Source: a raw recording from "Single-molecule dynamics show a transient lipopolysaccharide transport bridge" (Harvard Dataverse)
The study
The authors film single dye-labelled subunits (LptA, B, C, D or E) of the machine that carries lipopolysaccharide from the inner to the outer membrane of bacteria, inferred to be live Escherichia coli, and follow their motion and spot lifetimes.

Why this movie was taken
It is one of many tracking recordings, collected so that the behaviour of each labelled subunit could be measured in untreated cells. Yellow to white is LptC, the inner-membrane-anchored subunit (tag and dye not stated). Blue is cell bodies from one inverted phase-contrast still taken about 64 s earlier and repeated in every frame, so it cannot show change and may be offset. TIRF lights only the cell side next to the coverslip. One panel, 30.7 µm square, 0.080 µm per pixel; 150 frames 0.10 s apart, 0 to 15.2 s, the start of a 41 s recording. No stimulus is recorded. The crop was chosen as spot-rich; it is lightly smoothed and background-subtracted with fixed contrast, without bleach or drift correction. Spots may vanish by bleaching, blinking or leaving the lit zone, and some may be dye on the glass.

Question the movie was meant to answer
Where do LptC spots appear relative to the cell bodies, do they move or stay in place, and how long does each remain visible?

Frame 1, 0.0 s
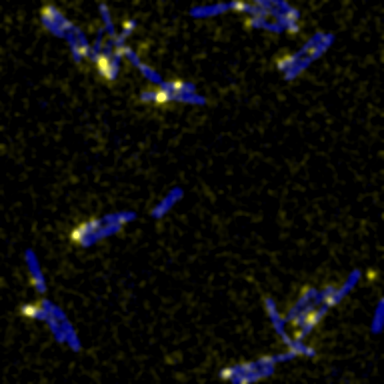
These rods, probably E. coli, must move lipopolysaccharide (LPS), made at the inner membrane, across the watery periplasm to the cell surface. Other work shows how: the ABC transporter LptB2FG uses ATP to lift LPS out of the inner membrane and pass it to LptC, whose single helix sits between LptF and LptG and whose periplasmic domain hands LPS on to LptA, which leads to LptD-LptE in the outer membrane (PMC9972910). LptC docked in a complete bridge is tied to both envelope layers and should barely move. Unbridged LptC should drift, since a plain single-helix protein diffuses at about 0.2–0.4 µm²/s in this membrane (PMC4276291). A large periplasmic domain may hold it back without any bridge, as TonB is confined to a radius of about 0.27 µm (PMC5147803). Bleaching or loss from the lit zone can also end a spot.

At this instant LptC appears as sparse discrete spots, mostly on or beside cells, as expected for an envelope protein labelled at low density. Several lie at cell ends or where neighbours touch, while the lone rod mid-field shows none. The brightest, elongated patch, in the upper cluster, probably holds several dye molecules; fainter spots could be single ones. One spot sits beyond a cell tip in the lower cluster and is probably dye on the glass: the cell image is offset by roughly 0.4 µm, but correcting for that moves the tip farther from the spot. A single frame cannot tell bridged from mobile LptC.

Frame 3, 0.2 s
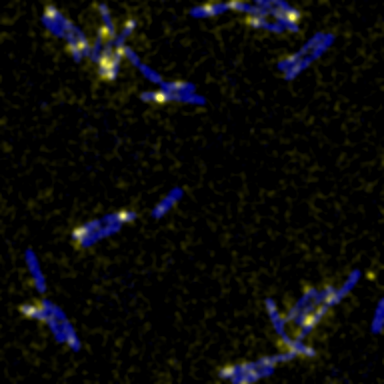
LptC already looks like a mixed population, with some molecules held in place while others appear or fade within a frame or two. The brightest compact spot on the paired cells below the upper cluster stays within about 0.1 µm, although it weakens at 0.1 s and recovers by 0.2 s. That fits LptC held in a complex, with the dip probably dye blinking, but 0.2 s is too short to establish a bridge. The spot beyond the lower cell tip also holds still, so immobility alone does not prove bridging: dye on glass would do the same.

Elsewhere, LptC brightens on thin cells in the upper cluster and toward one end of the mid-field pair, while signal fades from the pair at upper right. Free LptC diffusing around the cell in and out of the lit zone could do this, as could blinking or bleaching. The elongated patch now resolves into several peaks, supporting multiple molecules there.

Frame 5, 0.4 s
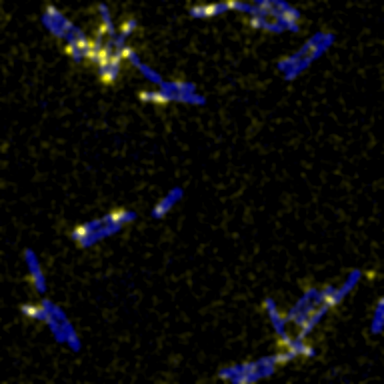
LptC now looks more mobile than before, and most of its spots keep one form for only a frame or two. On the mid-field pair, the LptC spot toward one end shifts stepwise along the cell by roughly 0.6 µm in 0.2 s, while signal at the opposite end stays put and sharpens. That pace would suit a protein drifting in the inner membrane without a bridge, although two molecules blinking in turn could mimic it.

On the paired cells below the upper cluster, the compact LptC spot stretches toward the nearby tip at 0.3–0.4 s, yet its centre stays within about 0.1 µm of where it began. A second spot lights up at the tip at 0.4 s, about 1.3 µm away. One molecule crossing that distance would be unusually fast for an inner-membrane protein, and the first spot is still there, so the tip spot is a second LptC. The stretched outline probably comes from another molecule passing close by, and the first LptC still looks held. In the lower cluster, the brightest spot all but disappears by 0.4 s, through bleaching, blinking or movement. The spot off the cell tip stays fixed, arguing against stage drift.

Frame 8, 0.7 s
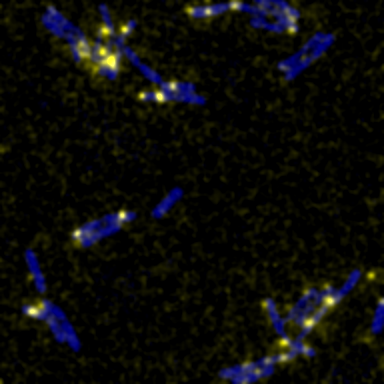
LptC on the paired cells below the upper cluster stays confined. The tip spot and its neighbour, about 1.4 µm apart, stay visible together through all four frames and shift little, which supports two separate molecules or groups. Docking in a bridge could restrain them, but 0.3 s cannot exclude slow membrane diffusion. A third spot strengthens along the other cell's edge and begins to shift.

LptC elsewhere still looks dynamic. In the upper cluster, the bright spot at the lower end lasts to 0.5 s and is gone at 0.6 s, just as signal about 1.3 µm away intensifies. A single jump would be very fast for an inner-membrane protein, so loss of one spot and brightening of another is likelier. On the mid-field pair, bright LptC ends roughly 0.5 µm closer to its cell end, as diffusion would allow. At 0.5 s, however, both positions glow at once, so two molecules trading brightness fit at least as well. The opposite spot dims and shifts slightly. LptC signal on the lone rod fades by 0.6 s, possibly through bleaching or blinking.

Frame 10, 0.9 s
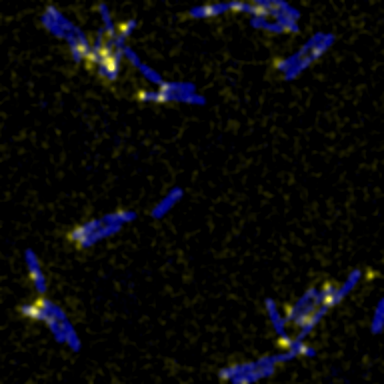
LptC on the paired cells below the upper cluster now shows both behaviours side by side. The tip spot stays within about 0.1 µm and its neighbour shifts only slightly while dimming, whereas the third spot, on the other cell's edge, moves in two similar steps, roughly 0.7 µm in 0.2 s, toward the tip end. That suits an LptC drifting unbridged in the inner membrane beside others that are restrained, perhaps in bridges, although overlapping blinking molecules could mimic it.

On the mid-field pair, both compact spots weaken by 0.8 s. The one that had shifted earlier stays faint, while signal at the opposite end spreads into a diffuse patch. Molecules moving during the exposure would blur this way, so that opposite spot's earlier stillness may not have meant stable docking. In the lower cluster, one spot holds on the long cell's edge while its neighbour blurs at 0.9 s. At the end of the topmost chain, LptC disappears between 0.8 and 0.9 s, possibly by single-dye bleaching or blinking.

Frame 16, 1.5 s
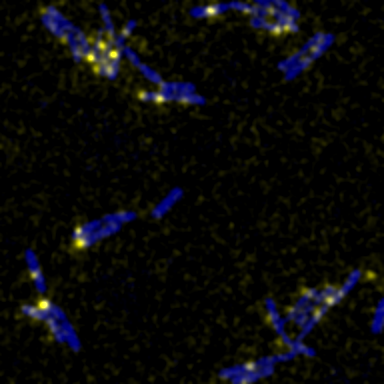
LptC now shows its held fraction more convincingly. On the paired cells below the upper cluster, the neighbour of the tip spot has stayed in view since the first frame and the tip spot since 0.4 s; in this interval the tip spot stays almost fixed and the neighbour moves only about 0.2 µm. A freely diffusing single-helix protein would cover nearly a micrometre in a second at the measured rate (0.2 µm²/s, PMC4276291), so docking in a bridge is plausible. Confinement of the periplasmic domain by the cell wall, a crowded pole or dye on glass could also restrain it. The third, mobile spot fades by 1.2 s.

In the upper cluster, the patch loses its lower peak between 1.0 and 1.1 s, supporting several dyes there, while two neighbouring spots then stay compact through 1.5 s. On the mid-field pair, the blurred signal resolves by 1.2 s into two spots about 1 µm apart, probably one at each cell's end: mobile LptC may have been captured, or other molecules became visible. The opposite spot flares at 1.2 s, then nearly vanishes, consistent with blinking, bleaching or departure.

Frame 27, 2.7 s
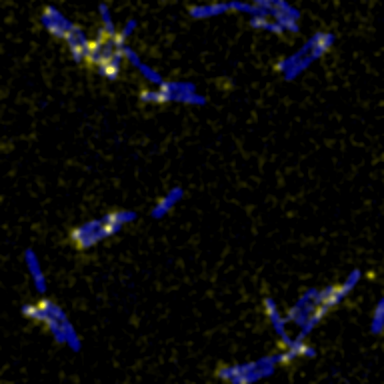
LptC's held fraction is now clearer: on the paired cells below the upper cluster, the tip spot and its neighbour have both lasted more than 2 s. The neighbour stays within about 0.15 µm, while the tip spot creeps about 0.3 µm inward by 2.2 s. Docking in a bridge would explain the tighter restraint; the looser one is also what an unbridged protein confined by the cell wall could show. The off-cell spot is at least as fixed, so a dye on glass could look similar.

Restraint can also end or go dark. In the upper cluster, one LptC spot stays within a pixel-scale distance of one place from 1.1 s to 2.6 s and is gone by 2.7 s; a peak about 1 µm away was already visible at 2.4 s, so it need not be the same molecule. Release, blinking or bleaching would fit. At that cluster's lower end, LptC brightens by 2.4 s and stays put.

On the mid-field pair, the end spots blur and weaken while others appear mid-cell, so the capture I suggested was at most brief. The lone rod regains signal at 2.4 s, probably as LptC enters the lit zone or a dye recovers.

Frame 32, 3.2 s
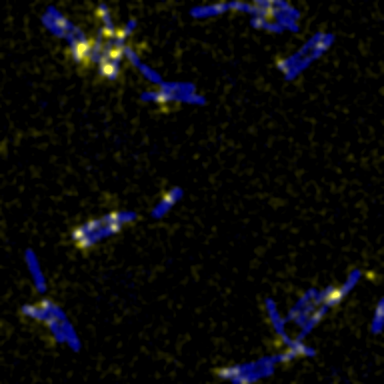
LptC held at the tip of the paired cells below the upper cluster reaches the end of its visible life: after about 2.6 s spent within roughly 0.3 µm, the spot is clear at 3.0 s and absent at 3.1 s. Loss within one frame fits bleaching or blinking of a single dye, so it does not show that a bridge came apart. Its neighbour brightens at 3.1 s, but a 1.4 µm jump in 0.1 s is implausibly fast, and the neighbour dims again by 3.2 s.

Elsewhere LptC may be settling. On the long cell of the lower cluster, patchy signal gives way by 2.9 s to one compact spot that stays fixed to 3.2 s, as capture into a complex would look, although overlapping molecules could mimic it. In the upper cluster, the lower-end spot persists while another brightens about 1.4 µm away at 3.0 s and stays. By contrast, LptC at the end of the topmost chain is bright for only about 0.2 s.

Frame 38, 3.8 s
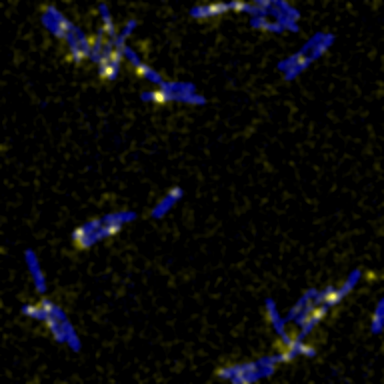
LptC now gives a clear example of motion on the paired cells below the upper cluster. A spot appears partway along at 3.3 s and advances toward the far end by about 0.8 µm by 3.7 s, blurring on the way, while the long-lived neighbour holds its position. That pace matches free diffusion of a single-helix inner-membrane protein (0.2–0.4 µm²/s, PMC4276291). The neighbour then brightens sharply at 3.8 s, probably because a dye recovered or another LptC arrived. A spot just off these cells, visible for about 0.3 s from 3.2 s, is probably dye on the glass.

LptC on the lone rod offers a possible switch from restrained to mobile: it stays compact from 3.2 to 3.5 s, and by 3.8 s signal lies about 0.8 µm closer to one tip. At 3.6 s both places glow weakly together, so blur of one moving molecule or one dye fading while another appears fits.

Restraint persists elsewhere. LptC at the upper cluster's lower end has stayed put since 2.4 s, and the long cell's spot shifts only about 0.3 µm. LptC mid-cell on the thin rod leading to the paired cells barely moves from 3.5 s, too briefly to show docking. The upper cluster's bright patch breaks into separate spots and is faint by 3.8 s, supporting several dyes lost or dispersed one after another.

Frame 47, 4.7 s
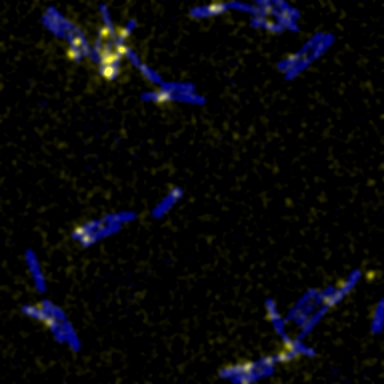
LptC gathers visible signal in the upper cluster, probably as more labelled molecules enter the lit zone or dark dyes recover. Its lower-end spot, in place since 2.4 s, is joined by a second peak at 4.3 s and more nearby by 4.7 s. Close packing there makes individual motion hard to follow, but two spots on the adjoining cell stay almost fixed for at least 0.4 s, compatible with docking.

On the paired cells, LptC drops sharply from its 3.8–3.9 s brightness by 4.1 s, flares once more at 4.2 s and falls back by 4.3 s, all at the same place. Blinking of one dye beside another, or brief visits by a second LptC, would do this; disassembly of a whole complex would not.

On the lone rod, LptC now rests near the tip through 4.7 s, so any release was followed by renewed restraint, perhaps polar crowding. The lower cluster's long-cell spot, in view since 2.9 s, creeps about 0.6 µm along the cell before it largely disappears by 4.7 s, slower than free diffusion but looser than a fixed bridge. Signal about 1.6 µm away was already visible at 4.5 s, so it is probably separate.

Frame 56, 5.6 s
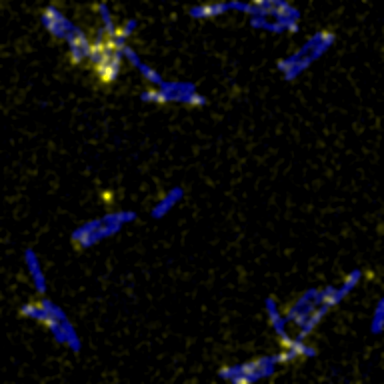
LptC on the paired cells below the upper cluster keeps its held site, in view since the first frame. Signal there brightens through 5.0–5.1 s and drops by 5.3 s; its centre shifts about 0.3 µm and returns, as would happen if a second LptC lit up close beside the first. By 5.5–5.6 s another peak lies about 0.7 µm toward the nearer tip and LptC appears at the opposite end, most likely as other molecules. Five seconds at one place suits docking, but successive molecules could sustain it.

LptC at the upper cluster's lower end also persists, with a brighter peak about 0.5 µm away at 5.6 s. At the lower cluster's cell junction, strong signal lasts from 4.9 to 5.3 s, then weakens. The lone rod's tip spot is gone by 4.9 s, so its renewed restraint was brief or its dye went dark.

A new spot, barely detectable at 5.5 s, shines about 1.5 µm from the mid-field pair at 5.6 s. It is probably dye or debris reaching the glass, not envelope LptC, showing that sudden appearance alone does not mark bridge assembly.

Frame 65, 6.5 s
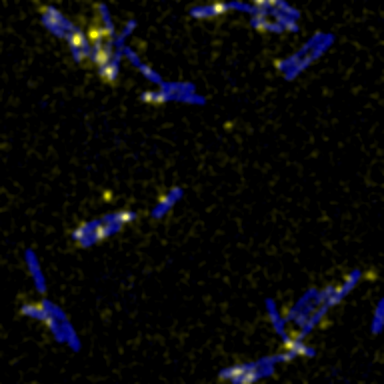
LptC keeps its restrained population, and a spot off the cells shows why brightness steps cannot be read as bridge changes. The recent arrival beside the mid-field pair stays fixed but drops to a dimmer level between 5.9 and 6.1 s. It probably carries several dyes and lost one, so it is likely an aggregate or debris on the glass. At the upper cluster's lower end, the brighter peak beside the older LptC site is lost by about 6.3 s, leaving signal at the older position; one molecule going dark or leaving beside another that remains would look like this.

On the adjoining cell, LptC stays nearly still from 5.9 to 6.5 s, as docking would predict. Nearby, a compact peak at 6.3 s gives way to a broad patch about 0.5 µm away by 6.5 s, consistent with unbridged diffusion or two molecules.

The mid-field pair regains LptC from 5.7 s onward, and by 6.2 s has spots at both ends and mid-cell. The far-end spot then holds for about 0.3 s, too briefly to show capture. The paired cells keep their long-lived site.

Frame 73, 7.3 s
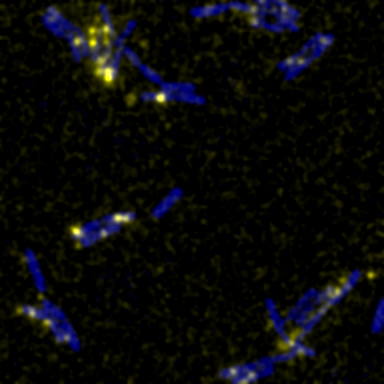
LptC at the long-lived site on the paired cells stays put and brightens at 7.3 s, while the spot nearer the tip, about 0.9 µm away, is gone by 6.8 s. Docked LptC could behave this way, with a recovering dye or a second molecule adding the late brightness.

Two off-cell spots show what the dye does without envelope biology. The one beside the mid-field pair weakens at 7.0 s and is nearly gone at 7.2 s. After its earlier step down, that suggests only a few dyes bleaching or detaching from the glass, so my "debris" reading was probably too strong. Another fades after 6.5 s and reappears at the same place at 7.2 s, as blinking would produce, so recovery on cells need not mean a new LptC.

On the lone rod, two LptC spots about 1 µm apart are visible together from 6.6 to 6.8 s. The mid-cell one stays within about 0.3 µm from 6.5 to 6.9 s and the one near the tip goes dark first, so this is a change of brightness between two molecules rather than one moving along the cell; both are lost by 7.2 s. LptC at the upper cluster's lower end persists, joined by a brightening neighbour.

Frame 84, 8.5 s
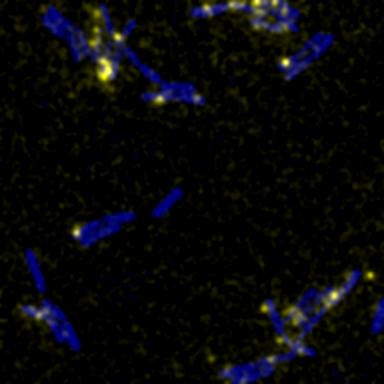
LptC keeps some sites occupied while visible molecules turn over around them. On the paired cells, the long-lived site dims after 7.3 s but stays within about 0.2 µm through 8.5 s, as docking would predict. LptC appears at both far ends of this pair around 8.0 s; one end has almost faded by 8.3 s and the other is brightest at 8.2 s, then weakens. These are probably separate molecules entering the lit zone or recovering, since the ends lie over a micrometre from the held site, on either side.

Elsewhere, restraint lasts from a fraction of a second to several seconds. In the lower-left group, one LptC site in view since about 3.7 s goes dark after 8.1 s, and one on the upper cluster's adjoining cell, held since 4.2 s, does so after 8.0 s. On the mid-field pair, LptC toward one end shifts little until 8.1 s and is absent by 8.3 s, while the opposite end spot persists. At the bottom cell's end, a compact spot stays from 7.8 to 8.3 s, then largely vanishes. Bleaching, blinking or undocking could end any of these. LptC gathers at one end of the upper-right pair from 8.1 s, too recently to show capture. The upper cluster's bright end splits into close peaks by 8.5 s, supporting several molecules there.

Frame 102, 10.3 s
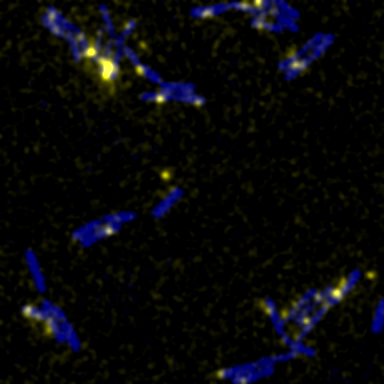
LptC at the long-lived site on the paired cells steps up in brightness at 8.8 s and then stays bright and within about 0.1 µm to 10.3 s. A second dye lighting up at the same place, on docked LptC or on another LptC arriving beside it, would do this; replacement of one molecule by another remains possible. LptC at the bottom cell's outer end settles within about 0.5 µm after 9.4 s and is then nearly fixed, but polar crowding could do this.

Visible LptC turns over elsewhere. On the upper-right pair, the end spot dims sharply by 8.8 s, yet weaker signal keeps returning at the same place to 10.0 s. A second spot about 0.9 µm away, probably on the neighbouring cell's end, holds from 8.9 to 9.8 s. LptC is therefore retained at these ends for a second or more, by docking or by polar confinement. On the mid-field pair, the end spot fades through 9.4 s; another, about 2.5 µm away, appears only around 10.0 s, so it is probably a different molecule. The upper cluster's separate peaks become one brighter patch from 9.1 s, probably several overlapping dyes.

On the lone rod, LptC is compact at 10.0 s and gone at 10.3 s, when a spot appears off the cell. Membrane-anchored LptC should not leave an intact cell, so this is probably dye on the glass.

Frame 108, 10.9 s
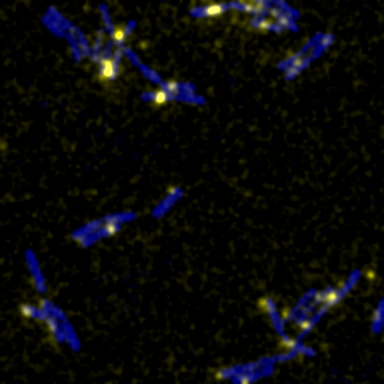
LptC at the long-lived site on the paired cells holds within about 0.1 µm throughout and brightens sharply at 10.9 s, as docked LptC would if a further dye lit up beside it. Several other spots, including the fixed one off the lower cluster, also dip at 10.8 s and recover together, so a brief focus change may contribute. At this pair's far end, LptC dims at 10.5 s, returns in place at 10.6 s and is gone by 10.7 s. That fits blinking better than repeated undocking.

The spot beyond the lone rod and LptC at the rod's tip are visible together by 10.7 s, so they are separate molecules. The off-cell one all but vanishes at 10.8 s after shifting about 0.2 µm, probably loosely stuck dye.

In the upper cluster, one LptC spot lasts to 10.7 s and is gone at 10.8 s. The new spot at 10.9 s lies more than 2 µm away, too far for inner-membrane diffusion in that time. The bright patch splits by 10.5 s, then merges and brightens again by 10.9 s, supporting several independently visible molecules.

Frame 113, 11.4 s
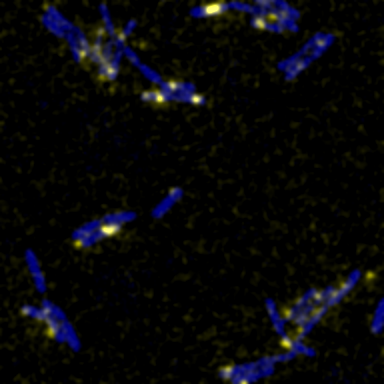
LptC at the long-lived site on the paired cells stays within about 0.1 µm as its brightness falls between 11.0 and 11.1 s, fitting brief emission from a second dye beside docked LptC. The mid-field pair brightens meanwhile, so a field-wide focus change is an unlikely cause. LptC then appears at the paired cells' far end, growing brighter in place from 11.2 to 11.4 s, and at the nearer tip only at 11.4 s. These are probably other molecules entering the lit zone or recovering.

In the upper cluster, the spot new at 10.9 s stays nearly fixed until 11.3 s and is almost gone at 11.4 s; bleaching, blinking or undocking could end it. The bright patch collapses between 11.2 and 11.3 s to weak peaks, so several dyes went dark or dispersed together.

On the mid-field pair, bright LptC seems to shift about 0.5 µm along the cell and back. At 11.1 s, however, two equally bright peaks stand about 0.6 µm apart at those same positions, so two nearly stationary LptC molecules trading brightness explain it better than one molecule diffusing to and fro.

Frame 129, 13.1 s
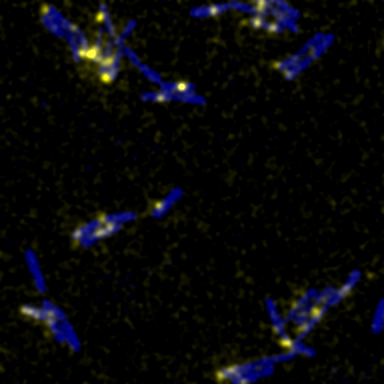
LptC at the long-lived site on the paired cells stays within about 0.1 µm throughout, bright until 12.4 s and dimmer from 12.5 s. Losing one dye while another LptC remains docked would look like this. The spot fixed beyond the lower cluster's tip shows the same signature with no membrane at all: at 11.9 s it falls in one frame to about half its brightness and stays there, as when one of two stuck dyes bleaches.

LptC also moves. On the paired cells, the far-end spot travels about 0.6 µm inward by 11.7 s and about 1.1 µm by 11.9 s, then fades, as unbridged LptC diffusing through the inner membrane would. On the other cell, LptC visible from 12.3 s shifts about 0.6 µm, then stops and brightens by 13.0–13.1 s, perhaps slowed by capture or polar crowding.

On the lone rod, LptC near one tip at 11.9 s gives way to a spot about 1.6 µm away by 12.2 s. That is too fast for typical membrane diffusion, so it is probably a second molecule; it shifts about 0.3 µm, is dark at 12.4 s, then stays nearly fixed. The upper-right pair also keeps an end spot from 11.8 s to about 13.0 s. The upper cluster lights up at several sites, more likely separate molecules becoming visible than one complex assembling.

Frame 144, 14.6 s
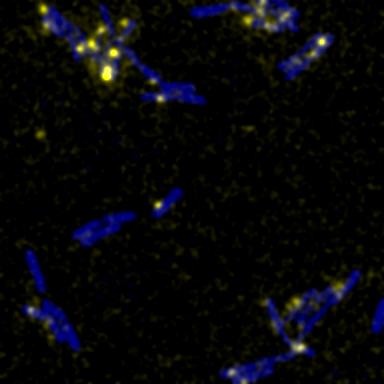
LptC at the long-lived site on the paired cells keeps its place while the light there changes. The spot stays within about 0.1–0.2 µm, is bright from 13.6 to 13.9 s and dim again at 14.1 s, as docked LptC would if a second dye emitted briefly beside it. The tip flash at 13.3 s lies about 1.7 µm away, so it is probably a separate molecule. On the other cell, the LptC that had slowed stays mostly within about 0.3 µm and is dark by 14.6 s. More than a second of restraint after its earlier drift supports temporary capture, but bleaching, blinking or undocking could have ended it.

On the lone rod, LptC has now stayed nearly fixed for about 2.3 s, its longest restraint there, though dye on the glass remains possible: a new off-cell spot below the upper cluster is equally still from 13.4 s. LptC at the upper-right pair's opposite end also holds, from 13.8 s. By contrast, the mid-field pair's two bright LptC peaks, last seen together at 13.9 s, go dark in turn, with one still visible at 14.0 s and neither at 14.1 s. Separate dyes bleaching or blinking explain this without coordinated release.

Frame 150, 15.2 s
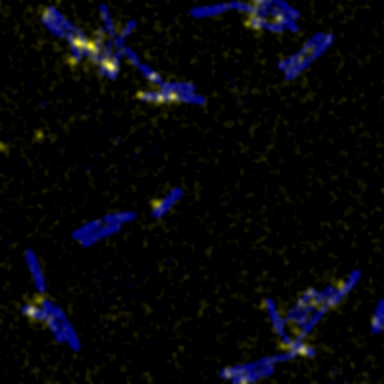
LptC at the long-lived site on the paired cells outlasts another exchange of visible neighbours. Its spot weakens at 15.0 s while signal appears about 1 µm farther along the cell, but it is back in place at 15.1 s and both peaks are visible by 15.2 s. That fits docked LptC beside a second molecule better than one LptC moving back and forth. The tip spot appears at 14.8 s and stays nearly fixed, too briefly to show capture.

At the upper cluster's lower end, two LptC peaks about 0.7 µm apart coexist at 14.9–15.0 s before the older one fades, so this looks like dye loss or departure rather than a move. On the upper-right pair, LptC's end spot fades after 14.7 s, ending its restraint; mid-cell signal was already present and is probably separate.

The lone rod's LptC has held for 3 s but dims at 15.2 s. The off-cell spot dims at 14.8 s and recovers in place, so blinking alone can still mimic loss and rebinding.

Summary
Lpt proteins form a bridge that carries LPS from the inner membrane across the periplasm to the outer membrane. LptC is anchored in the inner membrane and passes LPS to LptA. Other work suggests that bridged LptC should barely move and that free LptC should diffuse, at perhaps 0.2–0.4 µm²/s like a plain single-helix protein (PMC4276291). Confinement without a bridge is also possible, as for TonB (PMC5147803).

Both behaviours appeared here. One site on the paired cells below the upper cluster held LptC signal within about 0.1–0.3 µm from the first frame to the last, with brightness changes. That suits docking, possibly by successive molecules. Other sites kept signal for about 3–5 s, in the lower-left group (about 3.7–8.1 s), the upper cluster (4.2–8.0 s) and the lone rod (12.3–15.2 s). Elsewhere, LptC moved along the paired cells by about 0.7 µm in 0.2 s (0.7–0.9 s), 0.8 µm in 0.4 s (3.3–3.7 s) and 1.1 µm in 0.5 s (11.4–11.9 s), consistent with unbridged diffusion. Most other signals came and went within about a second. No bridge assembly, disassembly or LPS transport was directly visible.

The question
The movie answers this partly. Where: most LptC spots lie on or beside cells, about nine in ten once the cell image's offset of roughly 0.4 µm is allowed for. Movement: of isolated spots still visible 0.5 s later, about two fifths lay within 0.16 µm and a third had moved more than 0.3 µm. In a companion recording of LptE, anchored in the outer membrane, only about 2% moved that far, so much of the LptC is more mobile than an outer-membrane partner. Duration: nearly half of the followed spots lasted one frame and about 8% more than 1 s, while one site lasted the whole movie. These are visible times, not binding times: bleaching, blinking and exit from the lit zone shorten them, and replacement can lengthen them. A spot beyond the lower cluster's tip, too far out for the offset to explain, is equally fixed. It falls to half brightness at 11.9 s and is missing at 15.2 s, so neither stillness nor a brightness step proves bridging.

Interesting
1. The long-lived site changed brightness with little movement: short flares at 3.8–4.2, 5.0–5.2, 10.9–11.0 and 13.6–13.9 s, and a brighter level from 8.8 to 12.4 s. Several LptC molecules may visit one transport site, or dyes may blink. Confidence in the steps is moderate, in the cause low. Two-colour LptC labelling and fixed-cell intensity traces could separate these.

2. LptC repeatedly lit some cell ends and junctions, including one end of the mid-field pair and the upper cluster's lower end. Ends are not favoured in general: the mid-field pair's other end and both ends of the upper-right pair had about the share of spots their area predicts. Particular long-held sites may explain the impression better than polar retention. Confidence is low. Tracks mapped on cell outlines taken at the same time, compared with an unrelated inner-membrane protein, would test it.

3. LptC may alternate between restraint and motion. On the paired cells, one spot drifted about 0.6 µm from 12.3 s, then stayed mostly within 0.3 µm from 13.0 to 14.4 s; the lone rod may show the reverse at 3.5–3.8 s. Bridges that form and release would do this, but so could two molecules or cell-wall confinement. Confidence is low. Sparser labelling with a longer-lived dye, plus LptC mutants unable to bind LptA, should show whether restraint depends on bridging.

